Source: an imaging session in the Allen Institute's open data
# A change signal 275 µm down, with a memory of minutes

In this mouse's visual cortex, a tenth of a millimetre makes a large difference to how cells greet a new picture. About 275 µm below the surface, some 40% of excitatory cells respond more strongly when one familiar image replaces another. At 170 µm, only 8% do. Their collective burst is over after one flash, yet its size reflects a much longer past. It is larger when the image has been absent for four minutes than for twenty seconds, and responses as a whole halve early in the session, although the mouse has seen these pictures in 14 earlier sessions.

The burst is also related to what the mouse does next. This animal runs most of the time and brakes before it licks, and most of its apparent failures are correct answers given slightly too late. The cortex responds about equally before timely and late answers, and more weakly when the mouse runs on.

## The circuit and the task

Primary visual cortex (V1) passes signals to a ring of higher visual areas, including the lateromedial (LM), anterolateral (AL) and anteromedial (AM) areas. Excitatory neurons carry these signals, and local inhibitory cells regulate their strength. Here 793 excitatory cells in a four-month-old male mouse were imaged together with the calcium indicator GCaMP6f, about 11 times a second: 255 in V1, 206 in LM, 258 in AL and 74 in AM. Each area was sampled at two depths. The upper lies in layer 2/3. The deeper probably lies near layer 4, though its layer may differ between areas, since its cell bodies looked larger and sparser in the higher areas than in V1.

One of eight natural images flashed for a quarter of a second every 0.75 s. It repeated until another replaced it, and a lick within about 0.75 s of that change earned water. About 4% of flashes were omitted. The task lasted an hour, with five minutes of grey screen on either side, and a short film played ten times at the end.

The cells were sparse and selective, as expected. The median cell produced 1.7 detectable calcium events a minute. About 80% of cells in V1 and LM distinguished among the images, as did 76% in AL and 53% in AM. A core of 267 selective cells was strongly driven, brightening by more than 5% on average to their best image. The whole population identified the image on 97% of held-out flashes.

Below, "activity" means the summed size of calcium events. In whole-population averages each cell is scaled to its own mean, so that a few bright cells cannot dominate.

## The deeper cells announce a change

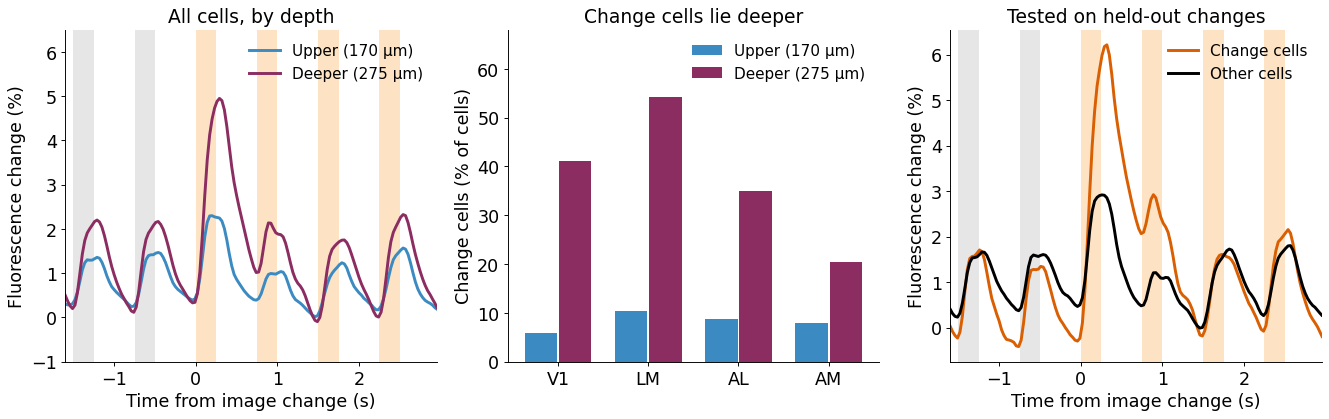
In the figure, grey bars mark the old image and orange bars the new one. In the deeper planes, the first flash of a new image evoked 3.5 times the activity of its later repeats. In the upper planes the factor was 1.8. Measured as fluorescence, the contrast was milder, 2.1 against 1.5.

The extra activity was concentrated in 179 "change cells", whose average response to the first flash significantly exceeded that to repeats, by at least 2% in fluorescence. They supplied about two-thirds of it. They made up 41% of deeper and 6% of upper cells in V1, 54% and 10% in LM, and 35% and 9% in AL. AM leaned the same way, 20% and 8%, but had too few cells to be sure. Cells picked on half of the changes gave a fivefold response on the other half, against 1.6-fold for the remaining cells. Only 16 cells clearly preferred repeats.

Most change cells also said which picture had arrived: 124 of the 179 were image selective on that first flash, and only about a tenth produced a detectable event on any one change. By the second flash their activity was back near its usual level. The mouse had generally stopped by then, which itself weakens responses, but most of the extra activity also vanished on changes it ran through.

The depth difference survived matching cells for event rate, noise and size. It was unchanged without the 61 cells correlated strongly enough to be possible duplicates. The neuropil, the mesh of fibres around the cells, also signals changes (2.0 times a repeat in the deeper planes, 1.7 in the upper). Depending on how strictly its glow is discounted, change cells make up between 20% and 60% of deeper cells, but they are always at least three times as common there as above.

Earlier work on this task proposed that synapses carrying the repeated image become depressed, so that a new image arrives through rested ones (Hu and colleagues, 2021, PLoS Computational Biology). Image-selective bursts fit that account. The depth profile adds a constraint, because the upper cells show only a weak version of the burst beneath them. One guess is that the deeper cells depend more on depressing feedforward input, while the upper cells are held steady by local recurrence and inhibition.

## The burst is weaker when the mouse runs on

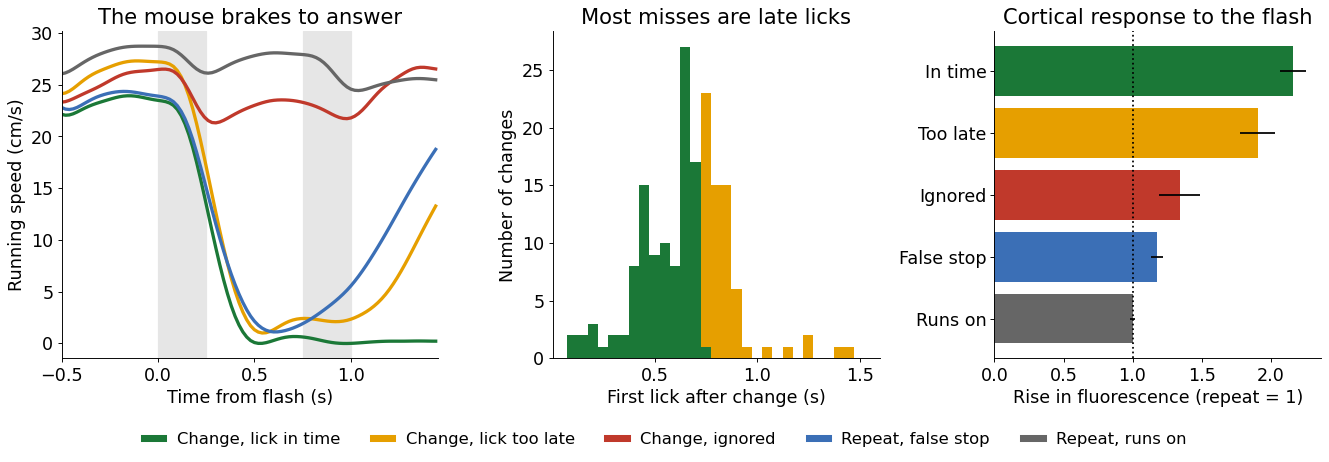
The mouse ran for 80% of the task, at a median 23 cm/s overall. It earned water on only 107 of 202 changes, or 53%. On another 65 it licked too late, at a median of 0.80 s, and on 61 of those it had braked hard. Its speed halved 0.27 s after the change on rewarded trials and 0.29 s after it on late ones, but on late trials it had been running faster, at 27 against 24 cm/s. Only 30 changes were ignored. The mouse therefore answered 85% of changes within 1.5 s, against 37% of sham changes in which the image stayed the same.

The cortex treated late answers much like timely ones. Here the response is the rise in fluorescence over the first 0.35 s, because the lull that follows a reward distorts the size of events just before it. Among changes met while running, the rise was 2.2 times that to a repeat before a timely lick, 1.9 times before a late lick and 1.3 times when the change was ignored (right panel, with standard errors). Timely and late trials did not differ after allowing for image, time in the session, speed, pupil size and gaze (p = 0.4).

Part of the weakness on ignored changes lay in the pictures. Three of the eight, which drove the cortex less than average, accounted for 25 of the 30. About two-thirds of the difference between answered and ignored changes remained after the same allowances (p = 0.006), although it was only marginal in calcium events.

The mouse supplied its own control for movement. On about 300 repeated flashes it braked and licked by mistake, with nearly the same deceleration and a similar shift of the brain. The response on these false stops was only 1.2 times normal. Braking alone does not make the burst.

Nor did the cortex fail to see the ignored images. The population identified the new picture correctly on all 30 occasions. Change cells still gave 2.1 times their usual response, against 2.7 times before an answer, while all other cells fell from 1.7 to 0.9. The weakening was therefore widespread. A decision circuit that sums cortical activity could produce this pattern. So could a fluctuation in attention that boosts both the response and the readiness to act. Either way, the burst is not the only trigger, since false stops happened almost without it.

## Cells register how long an image has been away

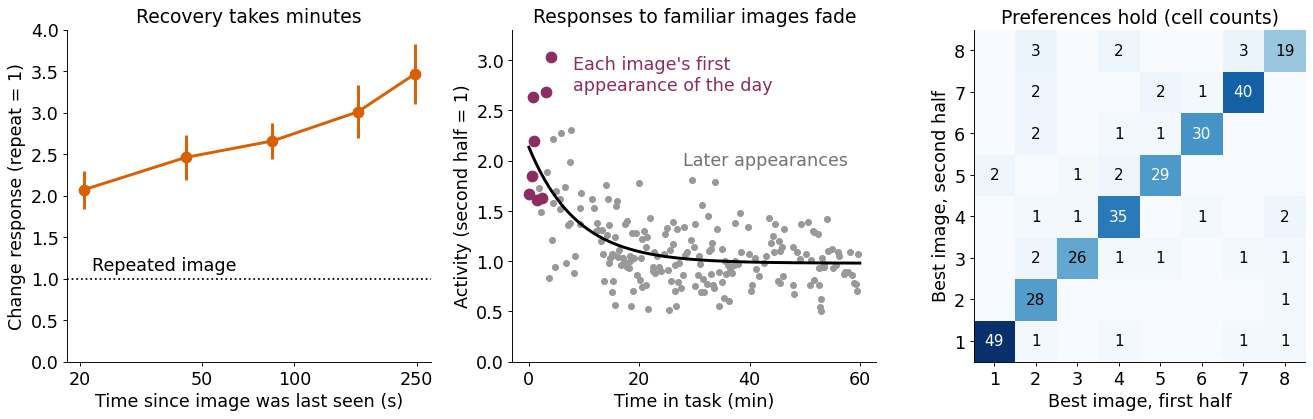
Each image returned after an absence of between 8 s and 7 minutes, filled by other images. After less than 30 s away, it evoked 2.1 times the activity of a repeat. After more than 200 s, it evoked 3.5 times, with no clear plateau (left panel, with standard errors). In change cells the response nearly doubled, from 4.6 to 8.9. In the whole population's fluorescence the rise was milder, from 1.7 to 2.2.

The effect held after allowing for both images in the transition, time in the session, running, pupil, gaze and the mouse's answer (p < 0.001 against shuffles). It also held among absences longer than 45 s, far beyond the decay of the indicator. It was specific to the returning picture, since the absence of unrelated images had no consistent effect.

This memory is much longer than the task requires, which is half a second. It is also much longer than the 1.5 s synaptic recovery assumed in the model of Hu and colleagues. A second, slower process seems to be involved, here or earlier in the visual pathway, perhaps a slow component of synaptic depression or an image-specific build-up of inhibition. The mouse made no evident use of it. It answered 82% of changes after the shortest absences and 84% after the longest, though with fewer than 40 changes of each kind a modest benefit could be missed.

## Familiar images lose half their effect, but preferences hold

Long familiarity had not exhausted the circuit's capacity to habituate. On its first appearance of the day, each image evoked between 1.6 and 3.0 times the activity it would evoke in the second half of the session, about 2.1 times on average. The excess decayed with a time constant of roughly nine minutes (middle panel). V1, LM and AL all showed it, starting at 2.4, 2.5 and 1.7 times, with no secure difference between them. The number of times a particular image had been flashed predicted the decline beyond what elapsed time could explain (p = 0.001).

The mouse ran faster and its pupil widened as the hour passed, but neither accounts for the fading. At matched speed or pupil size, the first ten minutes still produced 1.5 to 1.7 times the late activity. Optical drift may contribute a little, since cells that dimmed more also faded slightly more. But resting brightness fell only about 5% in the upper planes and under 1% in the deeper ones, which faded just as much. The closing film drove 4.7 events per cell per minute, against 3.7 early in the task and 2.6 late. The cells had not lost their ability to respond.

Of the 267 strongly driven cells, 50 weakened significantly and 8 strengthened. What they preferred changed much less. Of 294 cells with a response above 5% in the first half of the session, 87% had the same best image in the second half (right panel). Interleaved samples, which measure noise without drift, agreed for 91%. A little real change probably occurred: agreement between each image's first six and last six appearances was 73%, against 80 to 90% for equally small interleaved samples.

In passively viewing mice, V1 responses to gratings also decline over minutes, by a process that needs NMDA receptors and differs from the plasticity that builds over days (Chaloner and Cooke, 2022, Frontiers in Cellular Neuroscience). Something similar may operate here on rewarded images. It probably resets between sessions, although a single day's recording cannot show the reset.

## A one-second stop turns vision down

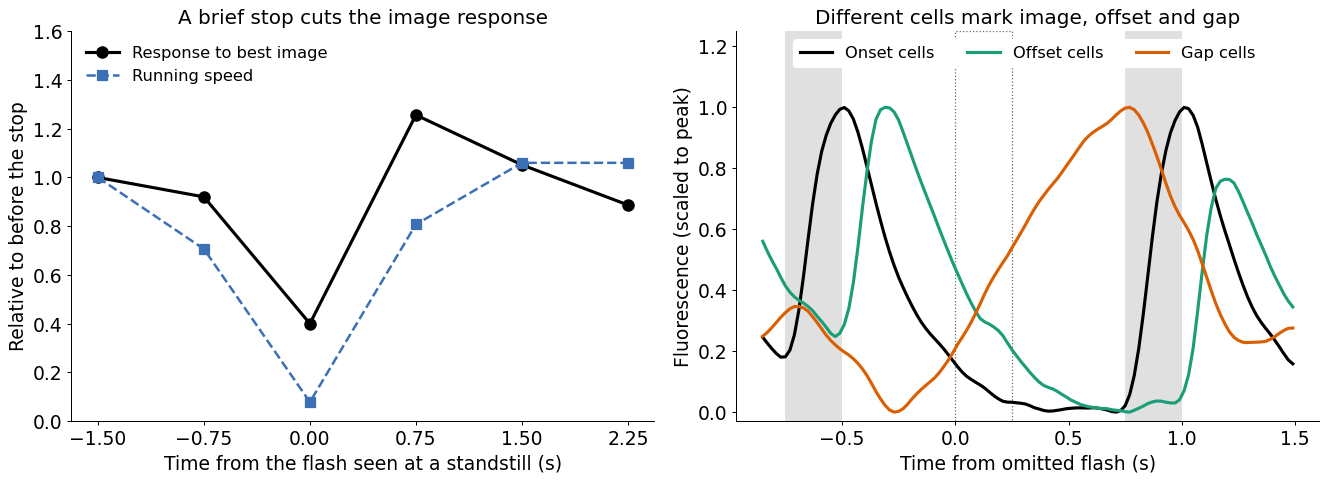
False stops also show how quickly behaviour alters individual cells, because the picture stays the same throughout and no water arrives. On 158 occasions the next flash caught the mouse almost stationary, its speed down from 25 to 2 cm/s. The strongly driven cells then responded to their best image at 40% of their earlier level. One flash later, with the mouse accelerating, they rebounded to 126% (left panel).

The direction was remarkably uniform. Fluorescence responses fell in 85% of these cells, significantly in 49, and rose significantly in only one. Gaze and eye opening did not change on average, and the pupil narrowed by just 3%. The neuropil response also halved, which argues against cell bodies merely slipping out of focus. The effect of speed saturated early: responses at 12 to 22 cm/s were as large as those above 29 cm/s.

Nearly every stop in the task included licking, so the two cannot be separated. The film, where licks were rare, gives only weak support: three running repeats evoked 1.3 times the activity of seven stationary ones, but two of those seven matched the running level. Locomotion is known to raise visual responses in V1, although the inhibitory circuitry involved depends on context (Pakan and colleagues, 2016, eLife). The speed of the change here suggests a fast signal tied to stopping or licking, or a brief dip in arousal, since the pupil narrowed and recovered just as quickly.

A small group did the opposite and became active as the mouse braked. There were 19 such cells, spread over LM, AL and AM, and none among the 255 in V1. They may receive motor or body-sense input, though the weakest of them could reflect brain movement.

## Other cells respond when the picture ends

Cells driven by image onset peaked a median 0.26 s after the flash began. Another 79 cells, 10% of the population, rose after it ended and peaked at 0.47 s (right panel, green). Most were image selective, and only 20 also had a strong onset response. When a flash was omitted, the group produced no second peak, so it followed the picture and not the rhythm.

Unlike the change cells, they were about equally common at the two depths overall. In V1 alone they leaned the opposite way, numbering 15 of 121 in the upper plane and 4 of 134 in the deeper one. Their responses could come from the contrast step back to grey, or from a rebound after image-specific inhibition. Because every flash lasted the same time, a long-delayed onset response cannot be excluded.

## A few cells climb through the gaps

Most cells grew quieter when a flash was omitted, but in 40 the average signal climbed steadily until the next image cut it off (right panel, orange). A typical one produced a detectable event on about one omission in seven. These gap cells formed 2% of V1 and 6% of the higher areas. About a quarter cared which image was missing. Only four were change cells, so a missing picture and a different picture engage largely separate populations.

Their climb began about a quarter of a second after every image ended, before the next was due. An omission simply let it continue. Yet it was more than a return to rest. On held-out omissions, gap cells were about three times as active as during minutes of grey screen. When the task ended, a single observation, they reached 6.5 times their task average 0.75 to 2 s after the first missing flash, and had largely subsided in the following three seconds. The population as a whole showed no burst at that moment. By contrast, the start of the film recruited 39% of all cells within a second, against 6% for an ordinary image change.

Inhibitory VIP cells are known to ramp in much the same way between familiar images and during omissions (Garrett and colleagues, 2020, eLife). They suppress other inhibitory cells, so the gap cells may be excitatory neurons that they release. A slow rebound from image-driven inhibition would also fit, with no need for a prediction.

The mouse did not treat the gap itself as a change. It braked on 3% of omissions, but on 51% of the flashes that followed one, compared with about 13% of ordinary repeats. Those returning flashes evoked 1.5 times the usual activity, as expected if a longer pause lets adapted inputs partly recover.

## What this session suggests

In this one mouse, which cells respond to a picture is fairly stable, while how strongly they respond depends on the last flash, the last few minutes, the day's accumulated exposure and whether the animal is running or has stopped to lick. The response to change is concentrated in the deeper cells of three areas, and tends to be weaker on changes the animal ignores. Each area and depth was sampled by a single field of view, and no inhibitory cells or synapses were recorded. The depth pattern therefore needs confirming in other animals, and the mechanisms remain proposals.

